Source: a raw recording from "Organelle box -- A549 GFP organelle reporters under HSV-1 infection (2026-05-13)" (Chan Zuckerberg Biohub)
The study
Live A549 human lung adenocarcinoma cells, each well carrying one GFP-tagged organelle marker, were filmed uninfected or infected with mCherry-tagged herpes simplex virus 1 (HSV-1) at MOI 3. The collection was made to record organelle markers, cell structure, nuclei and viral signal together over time.

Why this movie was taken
It is one field of the uninfected control (well A4; 9 control fields with this marker, 15 infected fields in well B4). No virus was added. Top left: GFP-tagged VPS35, a marker for retromer / endosomes, as a maximum projection that may not span the cells' whole depth. Top right: label-free phase, reconstructed from brightfield, one plane. Bottom left: the virus's mCherry channel, which reports infected cells, one plane. Bottom right: Hoechst (DNA), one plane. Spinning-disk confocal, 0.352 µm per pixel. Only 8 frames, at 0, 3, 6, 9, 12, 15, 18 and 21 h after virus was added to the infected wells; cells can move, divide or detach unseen between frames. Fluorescence is shown with gamma 0.7 and fixed contrast; the brightest parts can saturate. No correction for bleaching, drift or focus. Fields of one well may overlap and are not independent replicates. The field was not chosen for what it shows and may be uneventful.

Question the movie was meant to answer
Without virus, do the VPS35 signal, cell shape and coverage, nuclei and mCherry channel change over 21 h, and if so, how?

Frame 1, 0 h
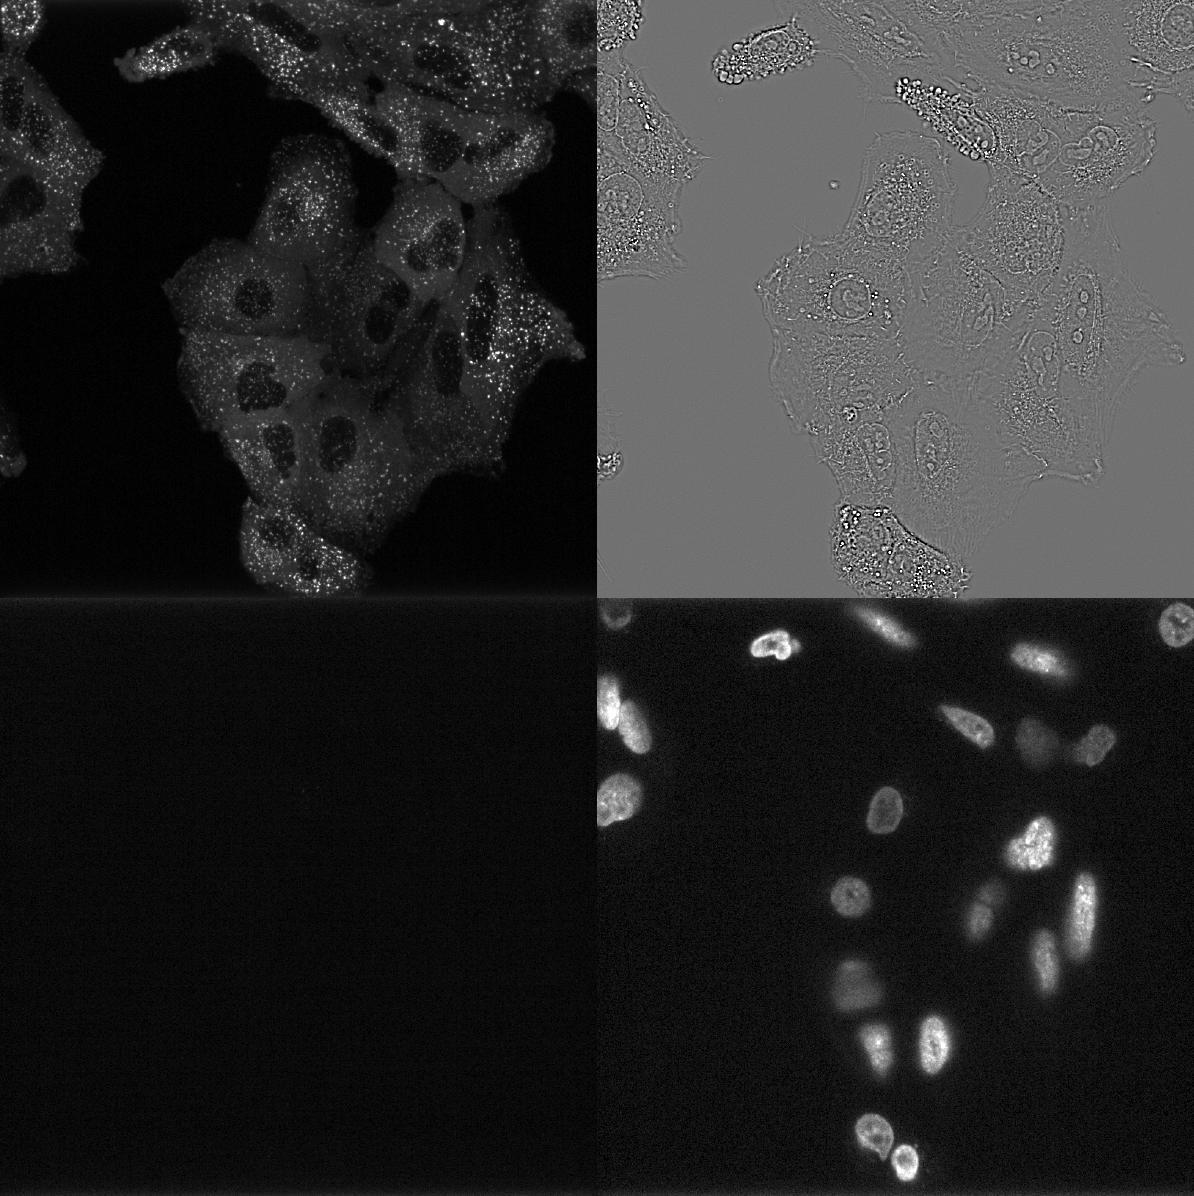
These A549 cells sort membrane proteins through endosomes, and the GFP tag follows VPS35, the scaffold subunit of retromer. In other work, VPS35 joins VPS26 and VPS29, is recruited from the cytosol to endosomes by Rab7 and sorting nexins, and helps return receptors to the Golgi or plasma membrane instead of letting them reach lysosomes. This uninfected well tests how far that system, and the cells carrying it, drift over 21 h without HSV-1.

At the start, retromer is in both of its expected pools: endosomal puncta scattered through the cytoplasm over a diffuse cytosolic haze, with nuclei mostly excluded. Puncta brightness differs among neighbours, probably through tag expression, endosome load or cell thickness. Most cells are spread in a cohesive island with thin, ruffled margins and open substrate around it, so they have room to migrate and grow. A few are compact and granular; the one at the upper left has a bright, lobed, rim-stained nucleus, suggesting stress or early death, though one frame cannot establish that. Other nuclei are mostly oval with visible nucleoli and no clear mitotic figures; the dimmer, blurred ones may simply lie outside the single Hoechst plane. The mCherry channel is dark, as expected without virus.

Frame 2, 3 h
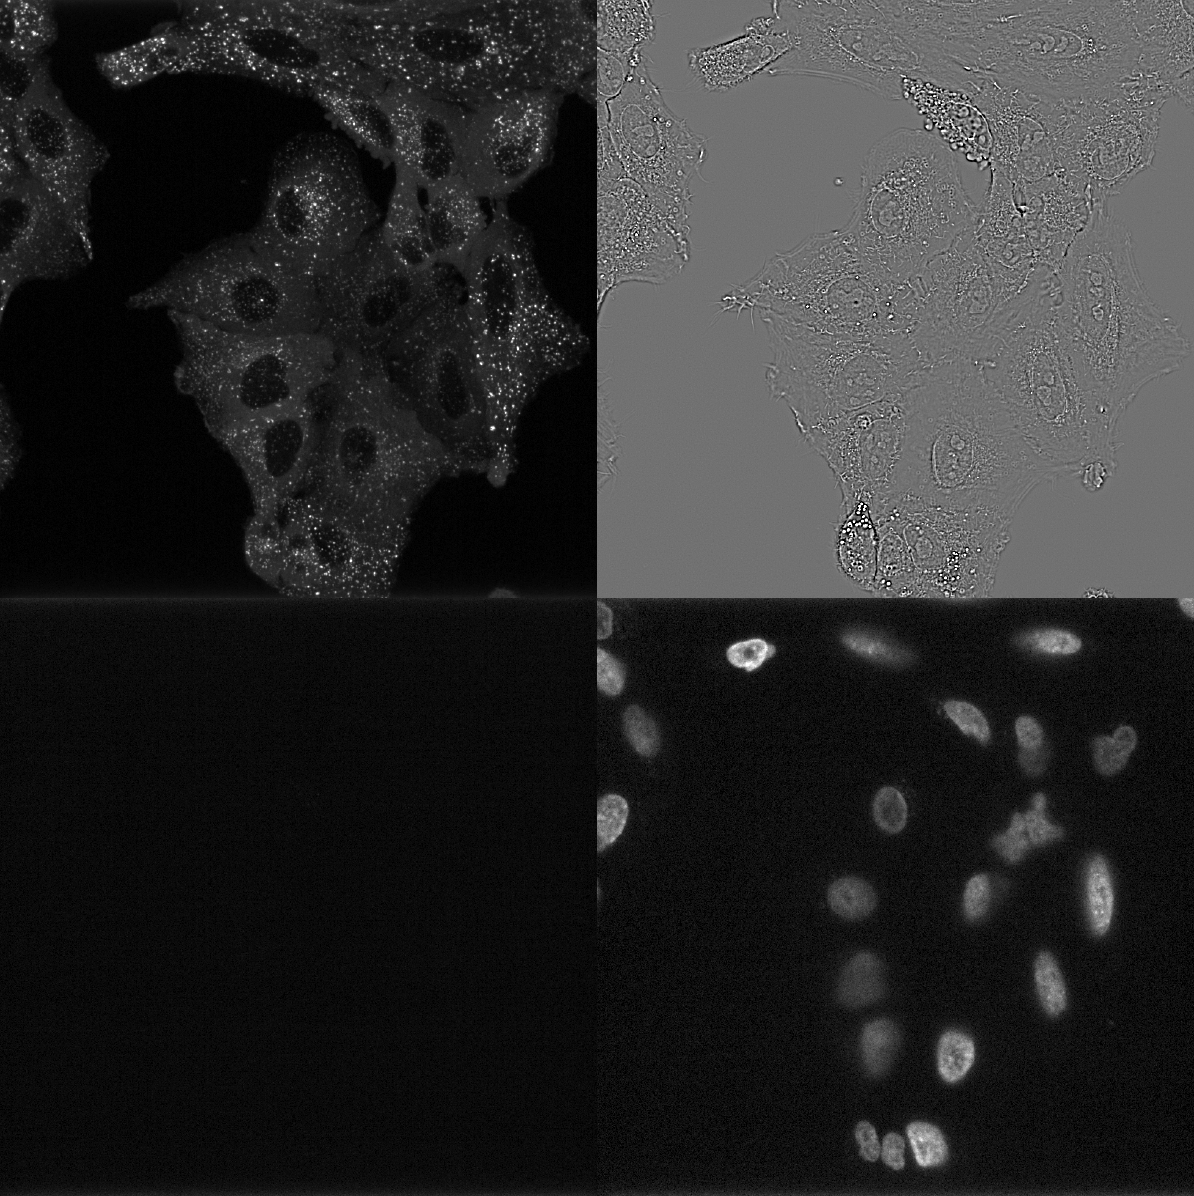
One uninfected cell has probably divided in these 3 h, while retromer stays in endosomal puncta over a cytosolic haze. At the upper right, the large lobed nucleus is now two irregular, dimmer nuclei side by side, and a border with an open cleft at its upper end runs between them. VPS35 puncta have gathered in two groups, on the nuclei's outer sides. Mitosis itself fell between frames, but nuclei, cytoplasm and endosomes are all split, which fits cytokinesis. Most nuclei in the field are dimmer or blurrier than at 0 h, so focus probably adds to the dimming.

The lowest cells have flattened and spread; three nuclei now lie where two were visible. The two smaller ones, with a border between them, could be another new pair, though a cell may have entered from the edge.

At the left of the island, one cell has extended a pointed protrusion tipped with fine, filopodia-like spikes, probably actin-driven exploration of open substrate. The compact upper-left cell still has a bright, rim-stained nucleus, but it is less granular and broadly attached, so early death now looks less likely. The mCherry channel remains dark, so these changes arise without detectable viral signal.

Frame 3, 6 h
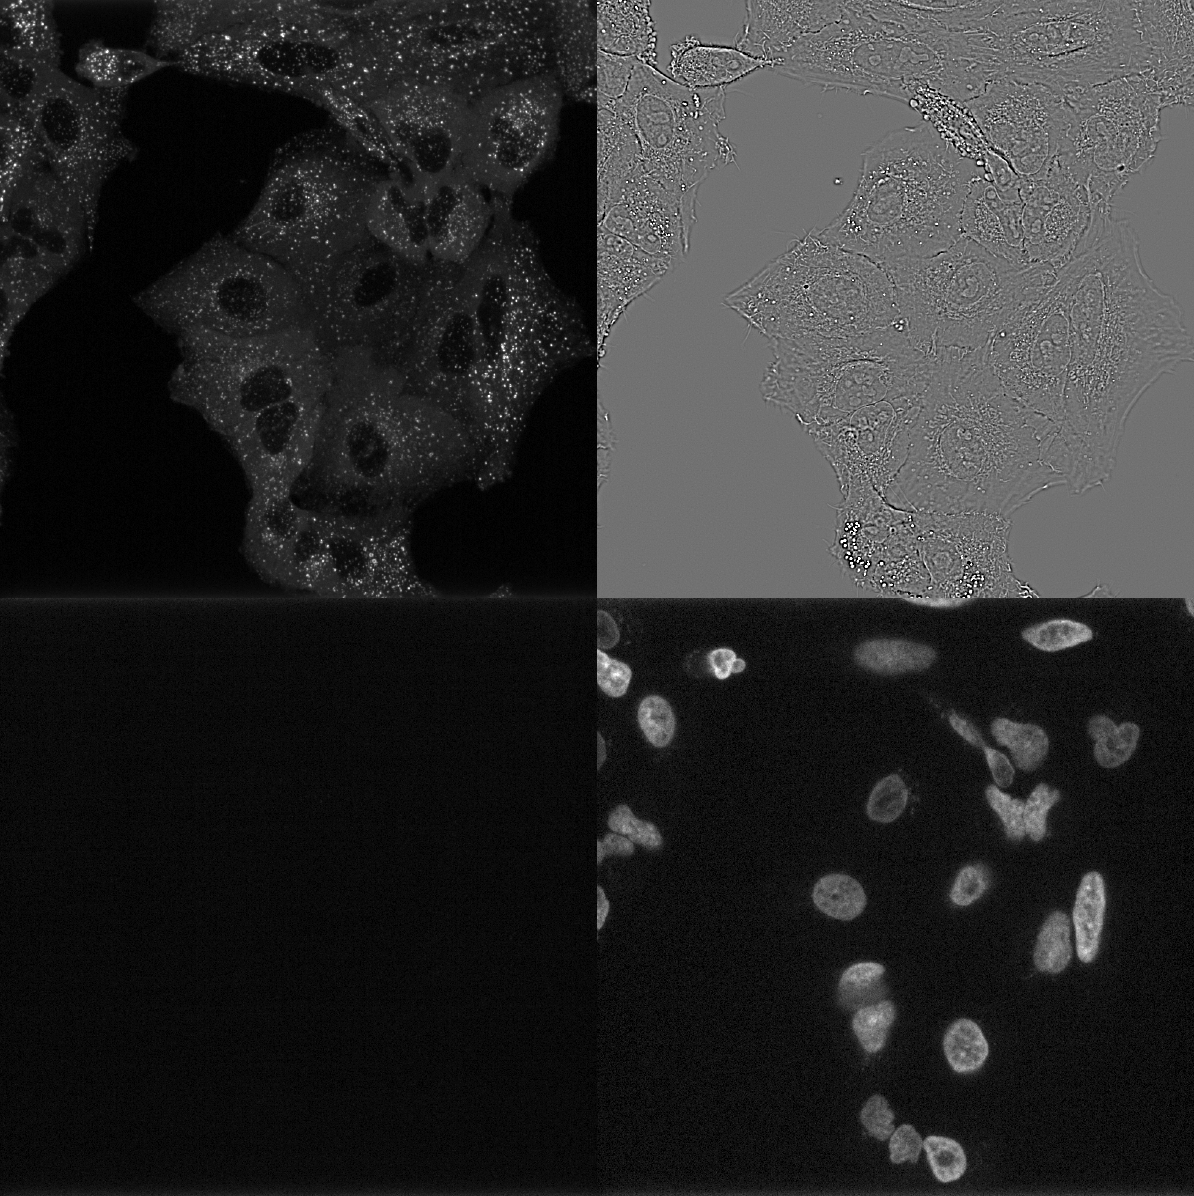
Division continues among these uninfected cells, while retromer sorting looks steady: VPS35 keeps its mix of endosomal puncta and cytosolic haze. In the left group, the single large nucleus in the lower cell has been replaced by two smaller ones, the fuller one bilobed, with a sharp cell border between them. A division finished out of view is likely, although a neighbour could have moved in from the field edge.

At the upper right, the pair I took as new daughters at 3 h are now clearly two cells. A border runs between their closely apposed, lobed nuclei, and each cell keeps its VPS35 puncta on the side away from its partner.

Just above, the granular cell has drawn into a thin spindle along its neighbours. Its nucleus is now dumbbell-shaped with a narrow waist, probably squeezed by crowding or migration, although a chromatin bridge would look similar.

The compact upper-left cell has retracted to a thin tether. Its nucleus is about a fifth smaller, still bright-rimmed and carries a bud, so my 3 h view that early death looked less likely now seems premature. The island's pointed leading cell has lost its spikes and smoothed its edge, consistent with protrusion turnover. mCherry remains dark.

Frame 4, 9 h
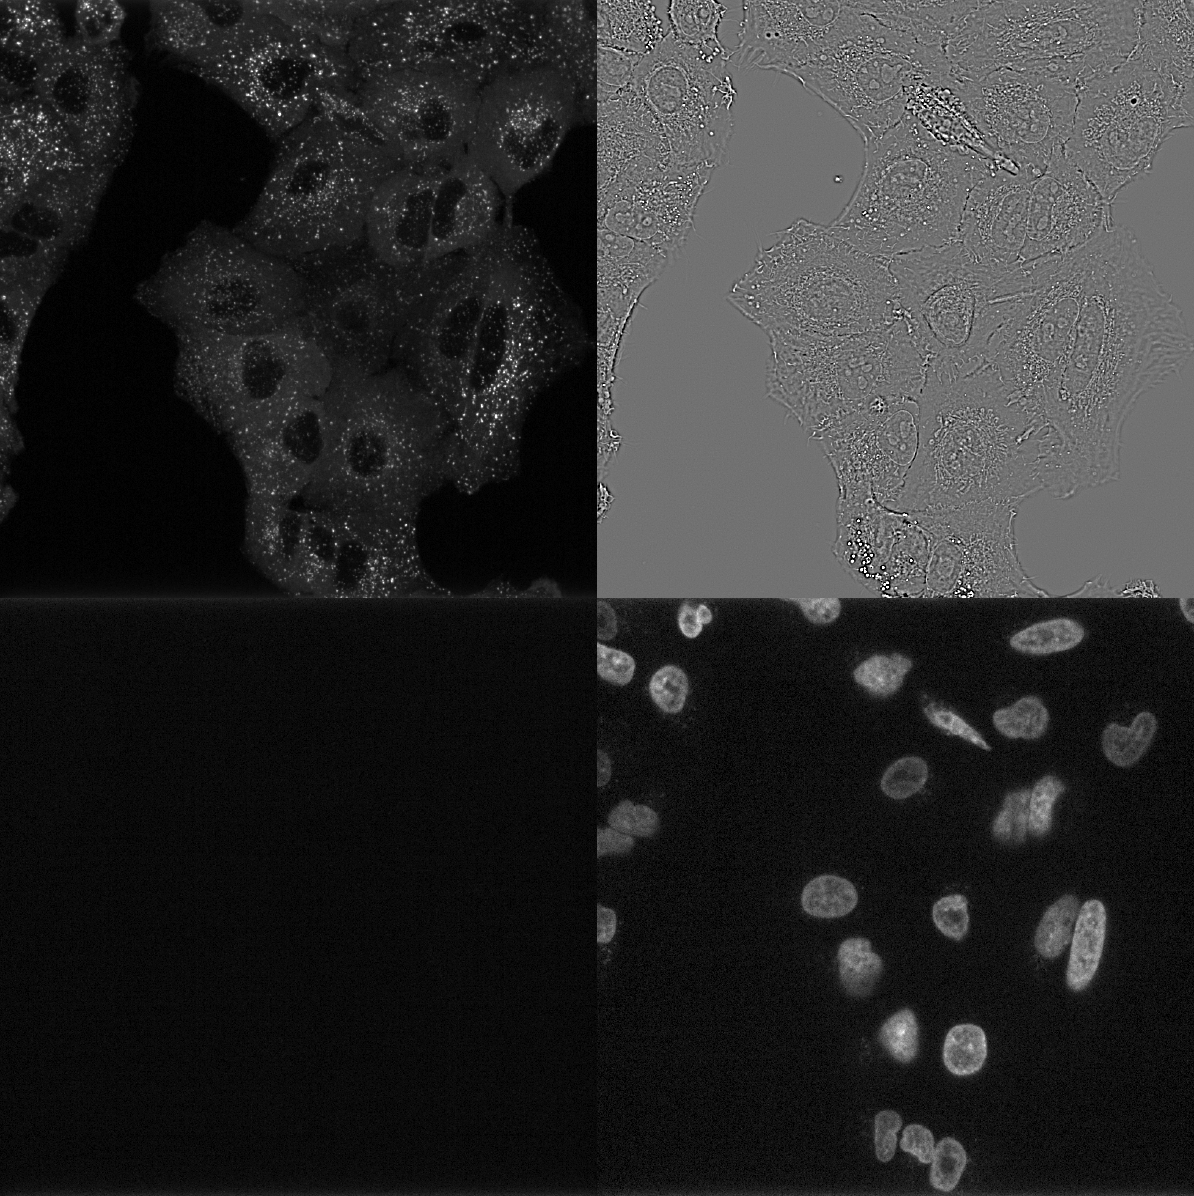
The uninfected cells spent this interval rearranging their contacts while retromer stayed in the same mix of puncta and haze. Beside the gap that separates it from the left group, the island now joins the cells above along a smooth, concave free edge, probably held by contractile actin. The left-hand group has also broadened its margin where a thin tail stood at 6 h. Farther down the island, two nuclei that were touching have moved apart as their cells shifted.

The granular spindle cell's dumbbell nucleus is now one bright, tapered body without a waist. This favours squeezing over a chromatin bridge, with the whole nucleus probably drawn to one side of the constriction. The upper-right daughters remain pressed together. Their nuclei have lengthened in parallel on either side of the border, and each cell still holds its puncta on the outer side, as expected if cytokinesis was complete.

The compact cell has lost its tether to the neighbouring cells and now sits against the left group. Its nucleus is still lobed and bright-rimmed, but nine hours without fragmentation argues against rapid apoptosis. mCherry remains dark.

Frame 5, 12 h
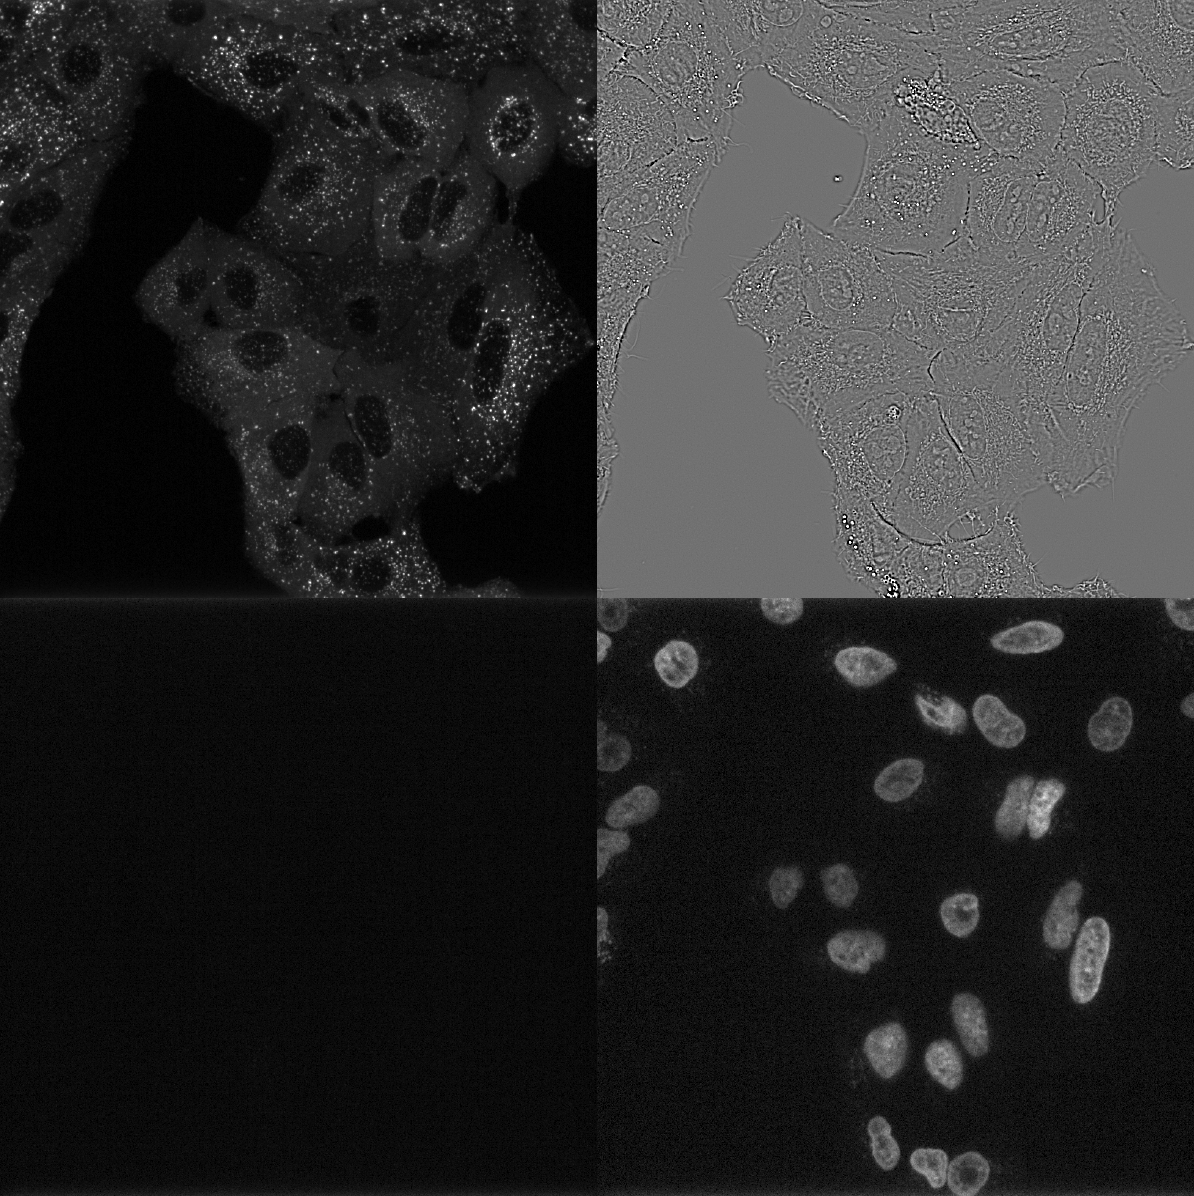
Proliferation is now the clearest process: two more uninfected cells probably divided in this interval. The island's pointed leading cell had one oval nucleus and now contains two smaller, dimmer ones with a border between them. Lower down, a single bright nucleus has likewise been replaced by two, with a new cell boundary between them. Mitosis itself fell between frames, but each paired change fits completed cytokinesis. All four probable daughters show VPS35 puncta, so retromer-bearing endosomes were evidently shared out and remain or have re-formed. In the leading pair the puncta lie mostly on the sides facing away from the sister, the arrangement the upper-right daughters have kept since 3 h.

The left group now meets the cells above the island, closing the gap at its upper end. The granular cell has shortened from a spindle, and its nucleus has widened, with streaked, patchy DNA. Squeezing may have eased, but stress or degeneration remains possible. The compact upper-left cell has gone from view, perhaps across the field edge or by detachment, so its fate is unresolved. The upper-right daughters stay side by side. mCherry stays dark.

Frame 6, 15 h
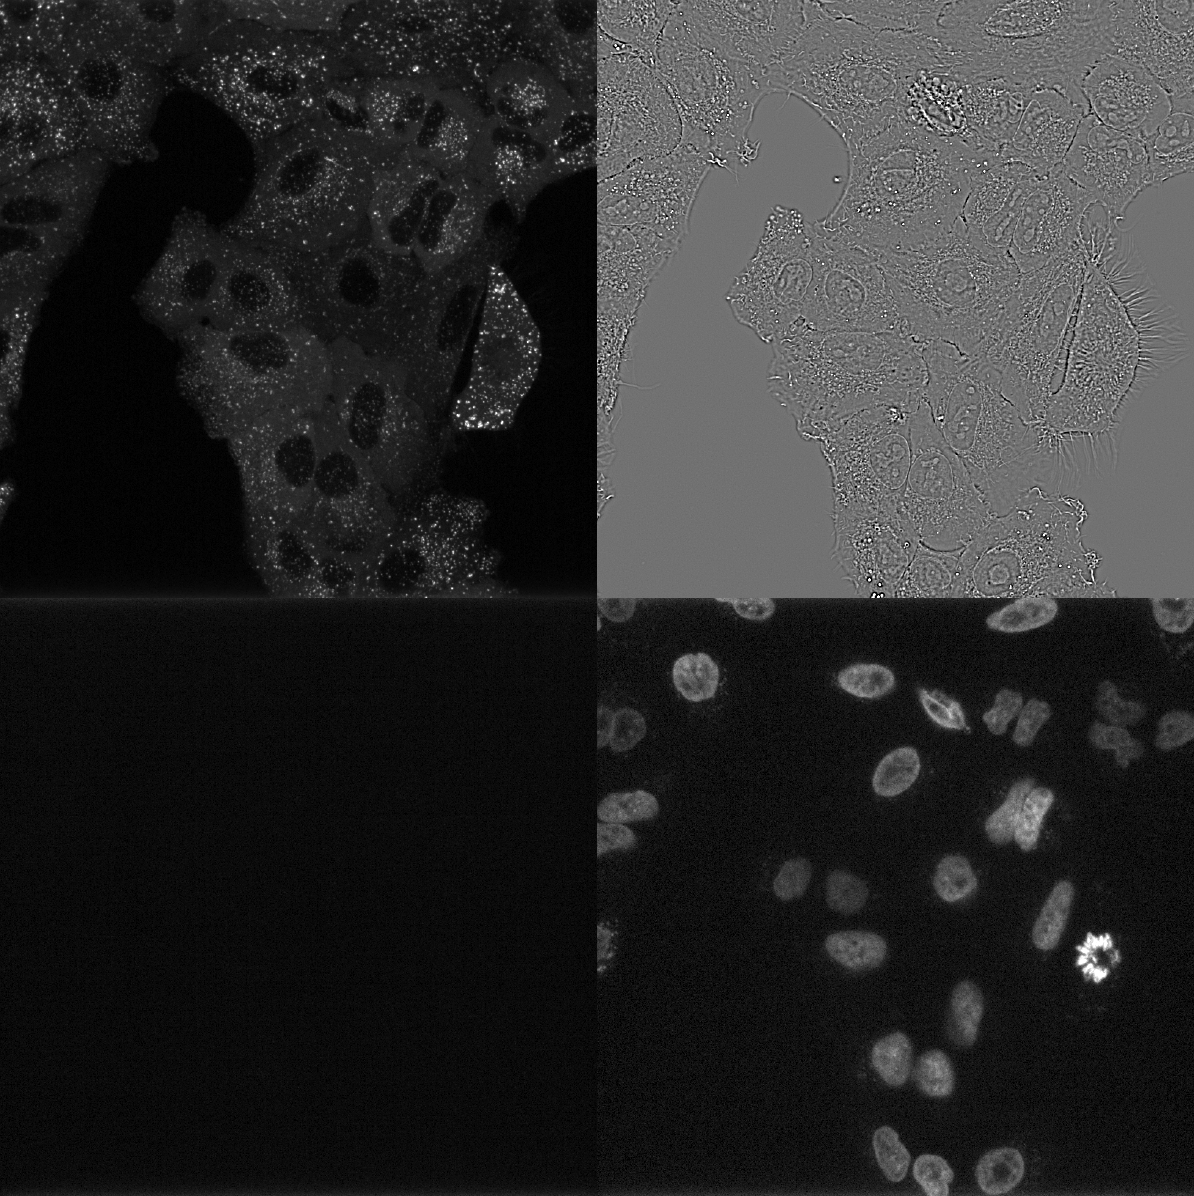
Mitosis is now caught directly: the elongated cell on the island's right edge has condensed its chromosomes into a bright rosette with a hollow centre, typical of prometaphase or a metaphase plate seen end-on. The cell has drawn in, leaving retraction fibres that mark its former spread and probably keep it anchored. VPS35 haze has entered the former nuclear area, rising to about two-thirds of its level nearby from about a third at 12 h, consistent with nuclear envelope breakdown. Puncta persist and look brighter, probably because the cell is thicker.

Two other divisions probably finished unseen. The kidney-shaped nucleus beside the granular cell has become two smaller ones with a border between them, and the rounded cell near the upper right edge is now two compact cells with dim, irregular nuclei. In both pairs VPS35 puncta cluster on the side away from the sister, a mirror-image arrangement that suggests each daughter set up its own endosome cluster.

The left group has advanced toward the island, narrowing the gap. The granular cell's nucleus is again thin, folded and bright-rimmed, so my suggestion that squeezing had eased looks doubtful. The older upper-right daughters persist as a pair; mCherry stays dark.

